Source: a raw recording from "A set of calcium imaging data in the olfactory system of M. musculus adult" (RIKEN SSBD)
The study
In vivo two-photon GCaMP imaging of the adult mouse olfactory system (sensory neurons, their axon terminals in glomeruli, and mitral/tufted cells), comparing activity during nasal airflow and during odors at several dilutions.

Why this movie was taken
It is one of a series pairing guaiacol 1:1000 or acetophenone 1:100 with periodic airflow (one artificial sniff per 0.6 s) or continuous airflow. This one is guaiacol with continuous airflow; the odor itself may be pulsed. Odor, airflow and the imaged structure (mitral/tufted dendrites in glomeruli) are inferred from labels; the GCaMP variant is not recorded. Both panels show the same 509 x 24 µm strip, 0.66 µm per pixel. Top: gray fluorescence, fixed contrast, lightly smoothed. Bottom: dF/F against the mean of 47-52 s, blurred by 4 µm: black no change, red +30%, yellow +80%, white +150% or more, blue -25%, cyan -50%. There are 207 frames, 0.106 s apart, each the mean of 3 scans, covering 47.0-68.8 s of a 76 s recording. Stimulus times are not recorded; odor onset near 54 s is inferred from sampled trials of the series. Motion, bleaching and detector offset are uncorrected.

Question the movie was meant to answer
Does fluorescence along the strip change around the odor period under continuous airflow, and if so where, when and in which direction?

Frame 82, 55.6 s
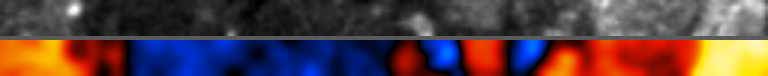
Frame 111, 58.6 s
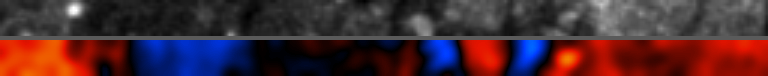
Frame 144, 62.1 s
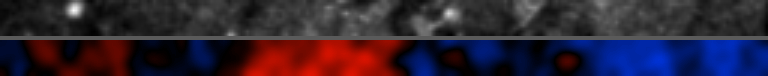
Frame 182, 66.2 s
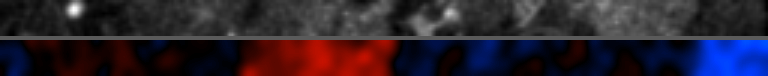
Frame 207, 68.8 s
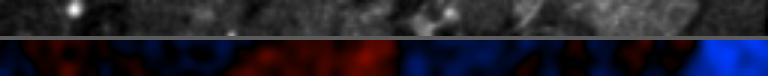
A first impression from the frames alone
The middle stretch rises when odor ends, while its neighbours fall. Seen: the stretch goes from about +8% to +24% between 60.7 and 61.0 s, within sharp borders, as the excited glomeruli drop to or below baseline. It wanes over about 8 s to 7-10%. The neuropil on one side is still suppressed at 60.7 s and weakly so at 61.3 s, so the rise starts before suppression has lifted next door. Inference: this fits a glomerulus-specific off-response, or release from inhibition private to this glomerulus, better than a general lifting of inhibition. Earlier notes report that a repeat reproduces it and that acetophenone leaves the stretch below baseline. Off-responses are known but uncommon in glomeruli.

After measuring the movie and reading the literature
One glomerulus brightens when an odor stops
In three of three guaiacol recordings, one patch of mouse olfactory bulb that had given only a brief burst at the start of the smell brightens by about a fifth when the smell ends and fades over several seconds, while its neighbours mostly return to normal or go dimmer.

What could not be tested comes first: every trial has one odor duration, there is no odor-free trial, and neither sensory input nor inhibition was measured. The cause is therefore inferred.

What is seen is solid. In 3 of 3 guaiacol movies of one field, a patch about 90 um wide brightens when the odor pulses stop, by 20, 21 and 16% dF/F over 61.1-63 s, while no pre-odor stretch of that length exceeds 2.5%. In movie 101 it climbs from 4 to 24% between 60.5 and 61.0 s and falls to 8% by 67-69 s. Every third of the patch and both halves rise. Three-scan averaging, the 4 um blur and the baseline division could soften borders, shift times by about a frame and scale the percentages, because detector offset was not subtracted; they cannot create a rise with this sign in one patch. The excerpt stops at 68.8 s, so full recovery is not seen.

The patch behaves like one glomerulus and responds strongly to acetophenone. It is not indifferent to guaiacol: 3 of 3 trials show an onset burst of 28-41%, a dip, and a slow creep to near baseline. This suggests excitation nearly cancelled by an odor-locked opposing force that lets go at offset. Support is mixed. Within pulses the patch leads the excited glomerulus in 101 and 102, as clipping would predict, but lags it in 103, and it leads by 60-70 ms even with acetophenone. Burst and after-rise patterns match poorly once brightness is removed.

The first reader's timing argument does not hold: the suppressed neighbour recovers in the same half second, later in two trials and indistinguishable in the third. Better evidence for a local event is that this one neighbour returns to baseline without overshoot. A mild elevation at columns 85-140 persists from the odor period, so the patch is not entirely alone. A lingering dilute odor tail and an effect inherited from sensory neurons remain open.

After acetophenone the patch falls 25% in both continuous trials but is raised and airflow-locked in the single periodic one. The first reader's contrast is thus true in 2 of 3.

Offset responses are known. The nearest paper opened, PMC13066794, reports seconds-long, inverted OFF responses in mouse mitral/tufted glomerular dendrites and proposes release of inhibition. What remains new is one repeated example with an onset-burst, near-silence, offset-rise sequence under imposed airflow. The source paper was not found; only its record was read.

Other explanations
Percentages overlap, as 1 and 2 concern the source of the drive.
1. Residual dilute odor that excites this glomerulus while strong odor is opposed (about 30%). For: ON burst at rising concentration, OFF rise decaying over seconds, persistent airflow-locked signal in 99. Against: other guaiacol-excited glomeruli fall to or below baseline within about 0.5 s (adaptation could hide a tail); ON and OFF patterns match poorly once brightness is removed. Not excluded.
2. OFF response or suppression inherited from sensory neurons (about 20%). Input not imaged. PMC8059884 finds mitral/tufted suppression nearly always matched by reduced glutamate input.
3. Intrinsic post-inhibitory rebound (about 10%). Against: net signal is already +0.4 to +2.8% before offset, and the suppressed neighbour does not rebound. Masked inhibition possible.
4. Movement, focus, bleaching, splicing or color map (under 3%). Against: 3 of 3 trials, gray panel agrees, sharp borders, in-plane shifts about 0.4 um or less in guaiacol movies (a check values tripled, because its scale was wrong), reversal in 97/98. The bright landmark is near display saturation, so it is a weak focus check.
5. Fixed delay from odor onset (about 5-10%). All trains last about 6 s. In 103 both train and rise come about 0.2-0.3 s later, which rules out a scan-clock artefact but not this rival.
6. Change in breathing at offset (PMC3610170 warns of it): unlikely with imposed airflow, but airflow mode is inferred and no breathing trace exists.

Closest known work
Nearest: PMC13066794 (opened). Two-photon imaging of mitral/tufted dendrites in mouse glomeruli: OFF responses anticorrelated with ON, lasting seconds, rebound excitation after suppression; suggests release of odor-evoked inhibition. Same: structure, sign pattern, duration, proposed cause. Differs: awake mice, 5 s passive odor, no imposed airflow. Left as new: only the ON-burst, near-cancellation, OFF-rise sequence in one identified patch under imposed airflow and pulsed odor; I did not see that in the passages read.
PMC4219419 (opened): off-responses occasional in mitral cells, none in almost 1000 tufted cell-odor pairs. Differs: single cells.
PMC3578271 (opened): OFF juxtaglomerular cells follow odor duration. Differs: interneurons; it ran the duration test missing here.
PMC8059884 (opened): glutamate input to mitral/tufted dendrites shows onset transients, slow rises and prolonged decay; suppression mostly inherited. Differs: no such OFF rise in the passages read.
PMC3610170 (opened): offset 'responses' can come from sniff bursts in awake mice.
PMC7335155 (not opened; listing only): antagonism in sensory neurons.

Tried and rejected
Drift/focus and color-map artefact: rejected, with the landmark-saturation reservation.
Local blob or edge motion making the rise: rejected, since all thirds and both halves rise.
Timing as proof of private release: not supportable.
Pulse-locked clipping as a consistent feature: 2 of 3, contrary in 103.
Same elements in ON and OFF: raw r 0.84, 0.53, 0.39 falls to 0.50, 0.23, -0.12 with baseline brightness removed; not supported.
ON/OFF inversion along the strip: r = -0.55, -0.58, -0.17, -0.19, -0.24, +0.54 in 101, 102, 103, 97, 98, 99; clear in 2 of 6.
Free-asymptote decay: unconstrained.

